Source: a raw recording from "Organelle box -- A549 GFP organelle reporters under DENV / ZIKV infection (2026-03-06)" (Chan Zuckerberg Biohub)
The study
Live human lung adenocarcinoma A549 cells, each well carrying one GFP-tagged organelle marker, are imaged every 6 h on a spinning-disk confocal: two uninfected wells, one with Dengue virus, one with Zika virus.

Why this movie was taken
It is one of 16 uninfected control fields for this marker (well B2), for comparison with the infected wells; nobody chose it for what it shows. Two grey panels show the same field. Left: GFP-tagged TOMM70, marking the mitochondrial outer membrane, as a maximum projection that may not span the cells' whole depth (gamma 0.7, fixed contrast; the brightest parts can saturate). Right: label-free phase reconstructed from brightfield, one plane. Nuclei and cell borders have no channel of their own here. Scale 0.353 µm per pixel, each panel about 210 µm wide. Only 4 frames, at 0, 6, 12 and 18 h after the first, so cells can move, divide or detach unseen between frames. No virus was added to this well. Bleaching, drift and focus are not corrected. Fields of one well may overlap and are not independent replicates.

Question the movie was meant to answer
Without virus, what do the mitochondrial marker's distribution and brightness, and the cells' shape, number and arrangement, look like over 18 h, and do they change?

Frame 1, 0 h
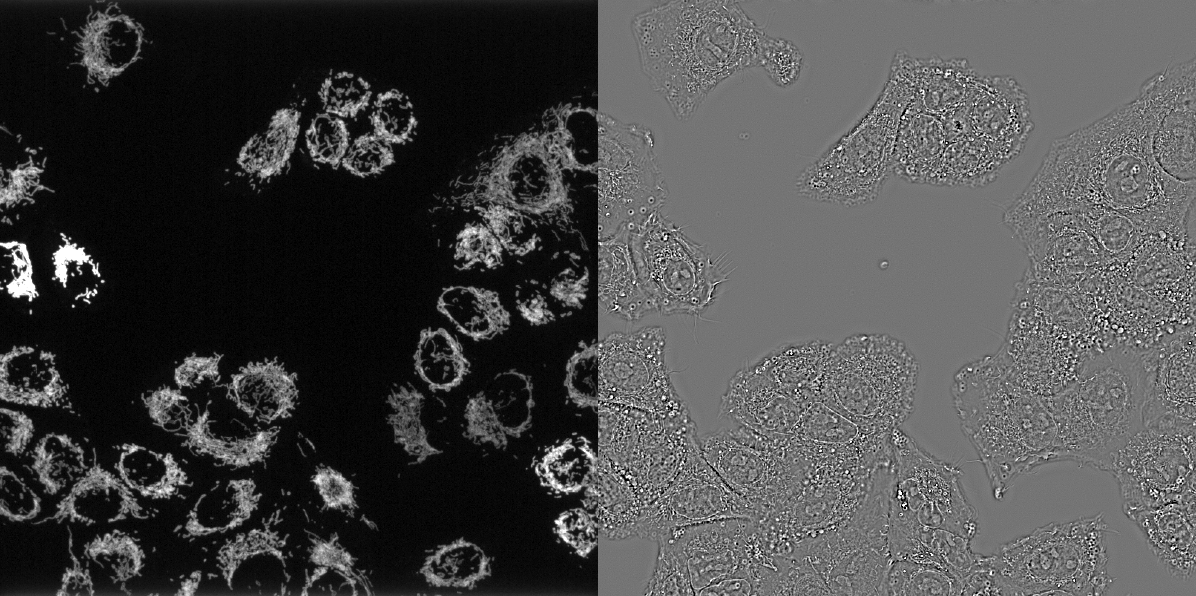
These A549 cells are lung epithelial cells growing as adherent islands, and GFP-tagged TOMM70 outlines their mitochondria. TOMM70 sits in the outer membrane as an import receptor, taking precursor proteins, especially inner-membrane carriers, from cytosolic Hsp70 and Hsp90. In other work it also links the antiviral adaptor MAVS to downstream signalling (PMC7583919), one reason to follow it in infection. Mitochondria normally fuse, divide and travel along microtubules, so their layout reflects both metabolism and cell shape. This virus-free well asks how much that layout, and the cell population, changes over 18 h by itself.

At the start the cells look healthy and subconfluent: phase shows flat, spread cells in cohesive islands covering about two-thirds of the field, with bare substrate left to grow into. Most cells gather their mitochondria around a signal-poor nucleus, as full rings or one-sided crescents, with threads and short rods reaching into thinner cytoplasm that is otherwise sparsely occupied. Two cells at the edge of the lower island do the reverse: their mitochondria form a dense central star, and at least one has several nuclear lobes or separate nuclei beside it, so it is probably multinucleate or lobed. No cell shows an obvious mitotic figure. The solitary upper cell ends in a granular lobe that holds no clear TOMM70 signal, so mitochondria have not entered this protrusion.

Marker level varies even without virus. Two neighbouring cells at the left edge are far brighter, probably from higher tagged-protein expression; saturation there makes their thick, clumped mitochondria unreliable evidence of altered shape.

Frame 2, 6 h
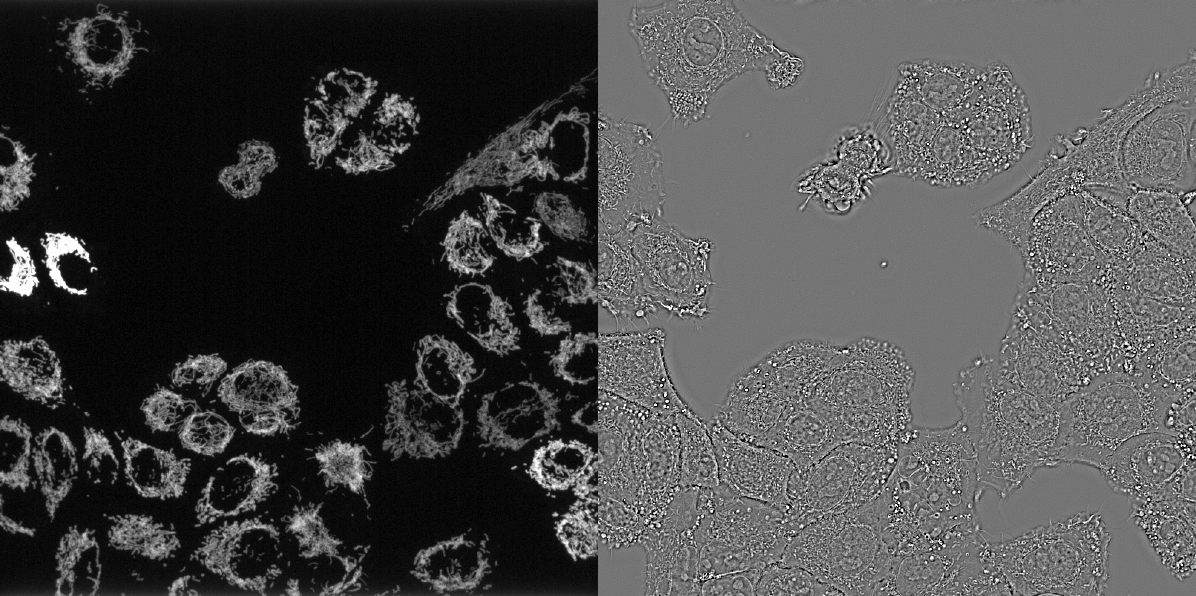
Division and cell spreading are remodelling this population without virus. Beside the four-cell island, the formerly elongated cell has rounded into two joined lobes with a blebbed, fibre-fringed border. TOMM70-labelled mitochondria fill both lobes, so this is probably late cytokinesis, with mitochondria shared between daughters, though a blebbing, dying cell remains possible. Its mitochondria look about 30% dimmer than at 0 h, probably because the rounded cell spreads them through a greater height than the projection samples, not because marker is lost. In the lower island, one broad mitochondrial crescent has been replaced by two smaller, compact networks, which suggests another division missed between frames.

The lower and right-hand islands now meet across part of their gap, as edge cells spread into free substrate. At the right island's margin, one cell has become a long wedge with its mitochondria drawn into parallel threads, probably following microtubules along the new cell axis; in frog pigment cells mitochondria share the local orientation of microtubules and lose it in nocodazole (PMC10008531).

Elsewhere the perinuclear networks persist and the two very bright cells stay bright. The solitary upper cell keeps its mitochondria close to the nucleus, and its granular lobe still holds none.

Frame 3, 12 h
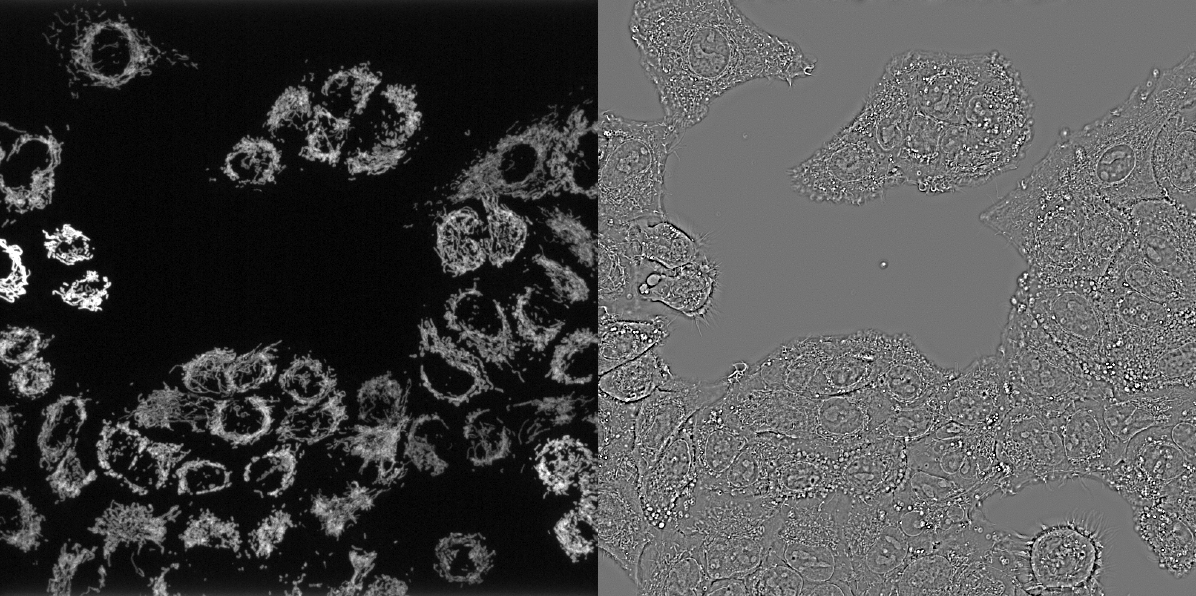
Proliferation and spreading keep filling the free substrate, and the mitochondria are reorganised with them. The two-lobed cell has resolved into what are most likely two respread daughters: the four-cell island now holds six TOMM70 networks, one in a flat new edge cell, and the daughters' mitochondria have regained nearly the mother's brightness. This favours cytokinesis over death.

One of the very bright cells has been replaced by two smaller networks in rounded, closely apposed cells with fine fibres at their border. They match each other and still shine about twice as brightly as most cells, but are clearly dimmer than the mother and much less saturated, so a high marker level was probably shared between daughters. Just below, another single network has become a compact pair, probably another division. At the opposite end of the range, the two dimmest large cells above the lower-right gap have given way to four cells with smaller nuclei and equally dim networks, probably two more divisions. In the gap, a previously spread cell has rounded up on retraction fibres and dimmed, consistent with mitotic entry, although its chromosomes are not visible. Not every division seems to finish: in the lower island a cell with one nucleus at 6 h now shows two abutting nuclei inside one mitochondrial ring, probably a binucleate cell.

The lower and right islands have merged more extensively. The wedge cell has broadened and its mitochondria again surround the nucleus, so their parallel alignment was reversible. The solitary upper cell's lobe has become a tapered arm, and mitochondrial threads now extend into it.

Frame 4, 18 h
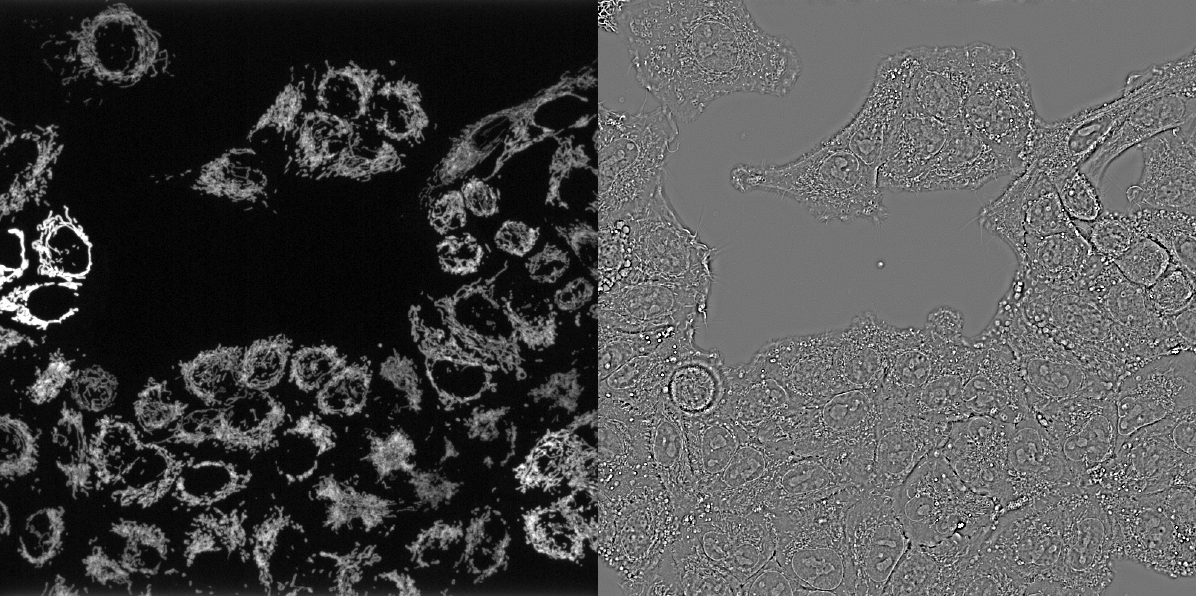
Division continues, and the daughters rebuild a spread mitochondrial layout as they flatten. The two bright daughters have respread, and their TOMM70 now rings large, signal-poor nuclei and is brighter than when they were rounded, partly saturating again, which supports an inherited marker level. Where the cell had rounded on retraction fibres, two networks lie in flat cells and most of the gap is filled, so it was probably in mitosis. Another cell, about 18 µm across, has newly rounded near the left edge: its threads spread through it, are dimmer than its neighbours', and no nuclear outline is visible, so it is possibly in mitosis. In the right island the close pair of networks has given way to four small ones, whose summed TOMM70 signal is nearly the same as the pair's, so two neighbouring cells probably divided within one interval. Two more compact networks sit beside them in rounded cells with sharp borders. The probable binucleate cell still holds both nuclei within one mitochondrial ring.

The upper island now touches the right one through stretched cells, whose mitochondria lie in parallel threads. One is probably the former wedge cell, judged by its position and nucleoli, so the same cell has aligned, relaxed and aligned again. A gap has opened behind them, so cell movement both closes and opens space. The upper island still has six networks, but its edge cell now extends a mitochondria-poor protrusion.

Across 18 h, cell cover rises from about two-thirds to nearly four-fifths of the field and layout follows cell shape, without a field-wide shift in marker brightness or a general network collapse.

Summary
These A549 cells grow as adherent epithelial islands, dividing and spreading into free substrate while their TOMM70-labelled mitochondria are rearranged to fit each cell's shape. TOMM70 is an outer-membrane import receptor, so the marker shows where mitochondria lie, not how well they respire. At 0 h most cells hold mitochondria as perinuclear rings or crescents with threads reaching outward. By 6 h an elongated cell beside the upper island had become two joined lobes, both containing mitochondria, and a stretched cell at the right island's margin had its network drawn into parallel threads. By 12 h the lobes had respread, most likely as daughters, the wedge cell had broadened, one very bright cell had become two, two dim cells had become four, and a cell in the lower gap had rounded on retraction fibres. By 18 h two flat cells lay there, the lower gap was largely filled, the bright daughters had respread, a close pair in the right island had become four, and stretched cells linked the upper and right islands. Proliferation and migration probably drive these changes together; most divisions fell between frames.

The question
The movie answers this partly. Without virus, cell number rises and cell cover grows from about two-thirds to nearly four-fifths of the field, and the lower and right islands meet by 6 h and merge more extensively by 12 h. The perinuclear mitochondrial layout persists in all four frames, while individual networks become compact in rounded cells, aligned in stretched ones and spread again afterwards. The median brightness of labelled mitochondria stays within about 6% of its starting value, and there is no general network collapse. Single cells do change: rounded cells look roughly 20-30% dimmer and their presumed daughters recover on flattening, so a brief dimming is not loss of marker. Bleaching is uncorrected and the brightest cells saturate. Six-hour gaps prevent secure lineage tracing or division counts, and one field cannot represent the well, though another field of the same well also gains cover at steady median brightness.

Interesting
1. Marker level appears heritable at both extremes. A very bright cell at 6 h is replaced by two matched bright ones, dimmer than it while rounded at 12 h and brighter again at 18 h; two of the dimmest cells are replaced by four equally dim ones. This could reflect stable expression differences within the line. Confidence is moderate, because saturation and cell height both affect brightness. Test by tracking lineages at lower exposure through the full cell depth and comparing GFP with total TOMM70.

2. Mitochondria align in stretched cells bordering gaps (6 and 18 h), and the 6 h wedge regains a perinuclear network by 12 h and probably realigns by 18 h. Tension or microtubule alignment could guide them. I am confident of the alignment, less of the cause. Test with microtubule imaging, low-dose nocodazole and micropatterned elongation.

3. Nuclear number seems to shape mitochondrial layout. A lower-island cell has one nucleus at 6 h but two abutting nuclei within one mitochondrial ring at 12 and 18 h, probably after failed cytokinesis. Nearby, dense star-shaped mitochondrial masses lie among several nuclear lobes or nuclei, already present beside one of them at 0 h. Such cells occur without virus, so they should not be read as viral fusion or network collapse. Confidence is moderate, because a hidden border between the two nuclei is possible. Test with nuclear and membrane labels at 10-minute intervals.

